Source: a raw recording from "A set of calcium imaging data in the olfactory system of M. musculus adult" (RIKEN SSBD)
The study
Two-photon GCaMP imaging in living adult mice at several stages of the olfactory system, comparing activity during nasal airflow (natural breathing, artificial sniffing or continuous flow) and during odors at several dilutions.

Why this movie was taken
It is one trial of a dilution series recorded under periodic or continuous airflow, not chosen for what it shows. Here: olfactory bulb, mitral/tufted cells (dendrites in glomeruli, inferred), GCaMP variant not recorded; valeraldehyde 1:100000 and periodic airflow, one artificial sniff per 0.6 s (all inferred). Both panels show the same 509 x 24 µm strip, 0.66 µm per pixel. Top: gray fluorescence, fixed contrast, gamma 0.8, lightly smoothed. Bottom: dF/F against the 41-46 s mean, 4 µm blur; black no change, red +30%, yellow +80%, white +150% or more, blue -25%, cyan -50%. 188 frames, 0.106 s apart, each the mean of 3 scans, cover 41.0-60.8 s of 315 s. Odor onset, the first of six presentations, is inferred at about 48 s from other trials' signals; no stimulus or breathing trace exists. No motion or bleaching correction; detector offset not subtracted.

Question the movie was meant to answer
Does fluorescence in this strip change around odor presentation or with the sniff cycle, and if so where, when and in which direction?

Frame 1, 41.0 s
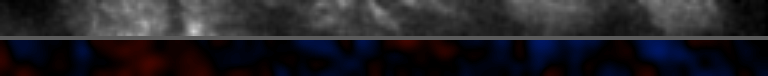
The strip probably crosses several glomeruli of the olfactory bulb, where mitral and tufted cells spread their apical dendritic tufts to receive input from the nose. Patches of GCaMP fluorescence roughly 50-60 µm wide, separated by dimmer gaps, fit glomerular neuropil, and the brighter streaks within them may be thicker dendrites; the strip is too narrow to show whole outlines.

In the mouse, each glomerulus collects axons from sensory neurons expressing one odorant receptor. Their glutamate depolarises the tufts, calcium enters and GCaMP brightens, while periglomerular and short-axon cells can restrain the output or push it below baseline. Airflow alone can also drive some sensory neurons, partly through their mechanosensitivity, so a glomerulus may follow the sniff before any odor arrives. The experiment asks how a very dilute aldehyde, expected near 48 s, adds to that rhythm, and whether different glomeruli rise, fall or stay unchanged.

At present the tissue is in its pre-odor state, within the baseline window. Calcium sits slightly above its mean in part of one glomerulus-like patch and slightly below it in the two at the opposite end. These small deviations could reflect sniff phase, spontaneous activity, slight movement or noise, and one frame cannot separate them.

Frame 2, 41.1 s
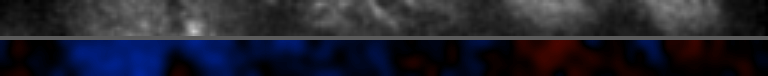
The first broad glomerulus-like patch loses calcium signal quickly: its GCaMP fluorescence falls in 0.1 s from slightly above its baseline mean to about 20% below it, and the streaked neuropil just beyond its dark gap dips with it. The neighbour of the last far patch moves the other way, to nearly 10% above its mean, while the last patch changes little. Odor is not expected for another 7 s, so this belongs to the pre-odor state.

One explanation is that airflow drives sensory axons only during part of each sniff, so glutamate release onto the first patch's tufts has paused while a glomerulus tuned to another phase is rising. A fall this fast is near the limit of common GCaMP variants, so a small tilt of the bulb with heartbeat or breathing could contribute. A tilt should disturb neighbouring neuropil alike, however, and the last patch barely takes part. Recurrence every 0.6 s would favour airflow-driven calcium.

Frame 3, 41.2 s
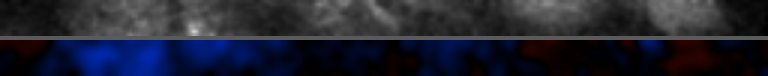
The tissue mostly holds the state it reached 0.1 s earlier, still well before the expected odor. The first broad glomerulus-like patch stays about 20% below its baseline mean, and the neuropil just beyond its gap is low with it, while the two far patches lie close to baseline. Because the low persists across two frames and fills the whole patch, single-frame noise is an unlikely cause. A trough in airflow-driven calcium lasting part of a sniff fits well; a brief displacement of the bulb is also possible.

The small differences between the far patches are within frame-to-frame variation and say little about separate inputs. The dim tissue between the middle and far patches also dips slightly, but it has so little GCaMP signal that a small fluctuation there looks large as dF/F, so I would not read it as inhibition. Whether the first patch recovers and dips again about 0.6 s later is the useful test.

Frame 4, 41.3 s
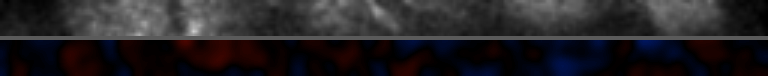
The first broad glomerulus-like patch refills with calcium signal, returning within 0.1 s from about 20% below its baseline mean to near it, while the neighbour of the last far patch slips slightly below. The low therefore lasted only about 0.2 s, which rules out slow drift and suits a trough between two bursts of airflow-driven input. Sensory axons releasing glamour-free glutamate with each sniff would raise calcium in the tufts again in this way.

The bright streaks at the edge of the first patch regain contrast with it. Those streaks may be GCaMP-filled dendrites that share the calcium rise, so their return does not by itself show movement into the optical section. A brief movement with heartbeat or breathing is not excluded by one excursion. The two explanations part over time: airflow-driven calcium should repeat at the 0.6 s sniff interval, whereas the animal's own rhythms need not.

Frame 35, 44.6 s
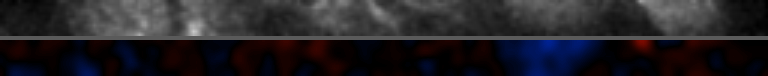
Several glomeruli follow the artificial sniff before any odor. Since 41 s the first patch has swung about 24% either side of its mean every 0.60 s, with six evenly spaced peaks, and the neuropil beyond its gap swings with it by about 17%. The neighbour of the last far patch follows more weakly, about 12%, and nearly in opposite phase, while the last patch wanders without this rhythm. At 44.6 s the first patch is falling through baseline just after a peak and the neighbour is near its low, so this is one phase of the cycle and not sustained inhibition.

Airflow-driven calcium is now the better explanation. The same strip under continuous airflow lacks the swing, and the tissue does not shift in plane with it, though small depth movements cannot be seen. Mechanosensitive sensory axons probably release glutamate once per sniff; sniff-locking without odor is known in the mouse bulb (PMC7378796). The opposite phase could reflect delayed input or inhibition.

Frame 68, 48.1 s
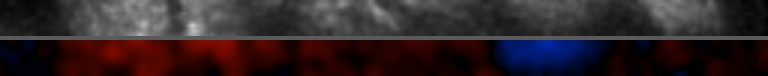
The sniff-driven rhythm continues unchanged, and no odor effect is visible yet. The first patch and the neuropil just beyond its dark gap stand about 15-20% above baseline at 48.1 s, just past a peak that is no higher than the preceding ones, and both were below baseline 0.3 s ago. The swing has kept its 0.60 s period and its size of about 23% since 44.6 s. The neighbour of the last far patch is low again, in its usual nearly opposite phase, and the last patch is back near baseline after about a second at 10-20% below it.

The rise crosses the dark gap and extends faintly into the middle patch, which follows the same phase with a smaller swing of about 7%. Shared airflow input to several glomeruli probably explains that spread. Valeraldehyde is inferred to start about now, but drive that had reached these tufts should lift the first patch beyond its ordinary peaks or hold it up through its next trough.

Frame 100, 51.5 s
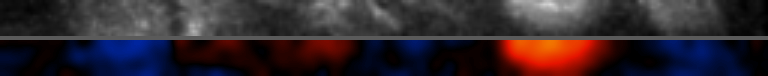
Odor has strongly excited three glomeruli, beginning at about 49.0 s. The neighbour of the last patch jumped by more than 200% within about 0.2 s and held there until 50.0 s. The first patch rose to about 155%, and a glomerulus cut off by the strip edge, between the middle patch and that neighbour, rose slightly earlier to about 180%. Sensory axons carrying sensitive receptors probably released glutamate onto these mitral/tufted tufts. The neuropil beyond the first patch's gap kept only its sniff rhythm and the last patch showed no clear rise, so the response is selective.

The first and edge glomeruli peaked twice, about 0.6 s apart, and were near baseline by 50.2-50.4 s. Two odor-laden sniffs could do this, but two peaks also occur under continuous airflow, so the odor itself was probably pulsed. By 51.5 s the neighbour is still 60-80% up, while the first patch swings around a mean about 16% below baseline. Sensory adaptation or inhibition could cause that undershoot.

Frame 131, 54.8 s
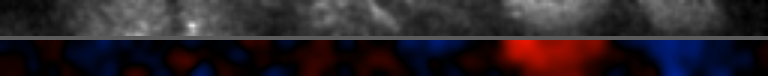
The neighbour of the last patch, the longest-lasting responder, is slowly calming down. Its cycle-averaged elevation has fallen from roughly 65% just after 51.5 s to about 40%, and the sniff rhythm still rides on it, from about 30% in troughs to 65% at the 54.3 s peak. Its early collapse has given way to a much slower decline, so some drive probably persists, such as odor lingering at sensitive receptors or prolonged excitation inside the glomerulus. Without a stimulus trace I cannot choose.

The first patch is recovering from the undershoot that followed its own odor response. It keeps the 0.60 s swing, now from about 28% below baseline to 10-18% above, and its mean has climbed to some 6-7% below. Recovery of sensory input or fading inhibition would fit; bleaching would not reverse. The last patch was briefly above baseline near 53.2 s before falling to 15-20% below. It wandered this far before the odor, so its low is not good evidence for lateral inhibition.

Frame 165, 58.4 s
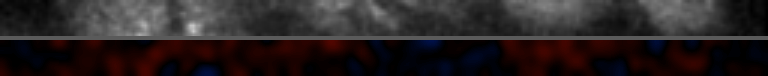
The long-lasting responder is close to baseline only in the troughs of the sniff cycle; its response is still fading. It passed 50% above baseline at 56.1 and 56.8 s and now averages about 15% above, with troughs near zero just before 58.4 s. Calcium is thus being cleared slowly, over several seconds, as drive from sensory input or local excitation weakens. Its opposite-phase rhythm continues, with peaks about 0.6 s apart.

The first patch has nearly completed its recovery. Its swing is again about 23-24% either side of a mean near baseline, so odor left the airflow-driven rhythm intact and its undershoot was reversible, which argues against bleaching. The last patch stayed 10-20% below baseline through most of 55.5-57 s and then returned to about its mean. That dip resembles one seen just before the odor, at about 47-48 s, and it came long after the main burst, so slow spontaneous change or focal drift explains it at least as well as inhibition from the active neighbour.

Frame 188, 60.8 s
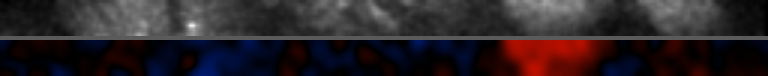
The longest-lasting responder brightens once more, but as part of its sniff-cycle rhythm. Its fluorescence rises from slightly below baseline at 60.6 s to roughly 35% above at 60.8 s, matching its peaks at 58.6 and 59.7 s in both height and phase; the beat expected near 60.3 s was almost absent. This is probably airflow-driven calcium varying from sniff to sniff on the last of the odor tail, and not a second odor response. The rise fills the same rounded neuropil, while the last patch stays within 15% of baseline.

The first patch peaked just before, about 25% up at 60.6 s, and was back at baseline by 60.8 s, in the same nearly opposite order as before the odor. Its swing has regained its original size and mean, so this glomerulus has recovered its airflow drive about 10 s after a strong odor response. The stable 0.60 s spacing favours sniff-locked input over the animal's own pulse or breathing.

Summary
Olfactory sensory axons release glutamate onto mitral/tufted tufts in each glomerulus; calcium then enters and GCaMP brightens, while local interneurons can restrain the output. Before odor, the first patch swung about 24% either side of its mean every 0.60 s, the neuropil beyond its gap followed in phase, and the neighbour of the last patch swung by about 10% in nearly opposite phase. Continuous airflow over the same strip abolished the rhythm, so periodic airflow drives it. The tissue showed no matching in-plane shift, and the last patch lacked the rhythm, so movement is a poor explanation, although depth movement was not measured.

At about 49.0 s three glomeruli responded together. The neighbour of the last patch rose by about 230%, held above 200% until 50.0 s, fell rapidly, then declined over some 5 s and remained 10-20% up near the end. The first patch and a glomerulus cut off by the strip edge rose by about 155% and 180%, peaked twice 0.6 s apart, and were near baseline by 50.2-50.4 s. The first patch then averaged about 16% low and recovered by about 58 s, keeping its rhythm.

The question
Yes to both. Fluorescence rose in three glomeruli from about 49.0 s, roughly 1 s after the inferred odor onset, and a similar response appeared in the continuous-airflow trial. Attribution to valeraldehyde still rests on timing, without a stimulus trace. The neuropil beyond the first patch's gap and the last patch gave no clear odor response. The only convincing decrease is the first patch's undershoot; the last patch's slow dips were as large before odor.

Fluorescence also changes with the sniff cycle, most strongly in the first patch and the neuropil beside it and more weakly, in nearly opposite phase, in the neighbour of the last patch. Airflow-driven calcium is the likely cause, probably through mechanosensitive sensory neurons, which are thought to contribute to sniff-locking without odor (PMC7378796).

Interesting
1. Airflow and odor engage different sets of glomeruli: the neuropil beyond the gap follows airflow but not odor, while the first patch follows both. Opposite phases could reflect input timing or inhibition. Confidence is high for the pattern, low for the cause. Image sensory axon terminals, and silence periglomerular or short-axon cells.

2. The double odor peak matches the 0.6 s sniff interval but also occurs under continuous airflow. Pulsed odor delivery is therefore likelier than sniffing alone to explain it, with moderate confidence. Record odor concentration in the nose and shift odor timing against the sniff.

3. The same odor left one glomerulus active for seconds and another below baseline. Persistent sensory drive or local excitation could hold up the first, and sensory adaptation or GABA-B inhibition of axon terminals could lower the second. The undershoot was smaller and shorter under continuous airflow, as if odor had temporarily reduced airflow drive; confidence is low. Compare all six presentations and block GABA-B receptors.

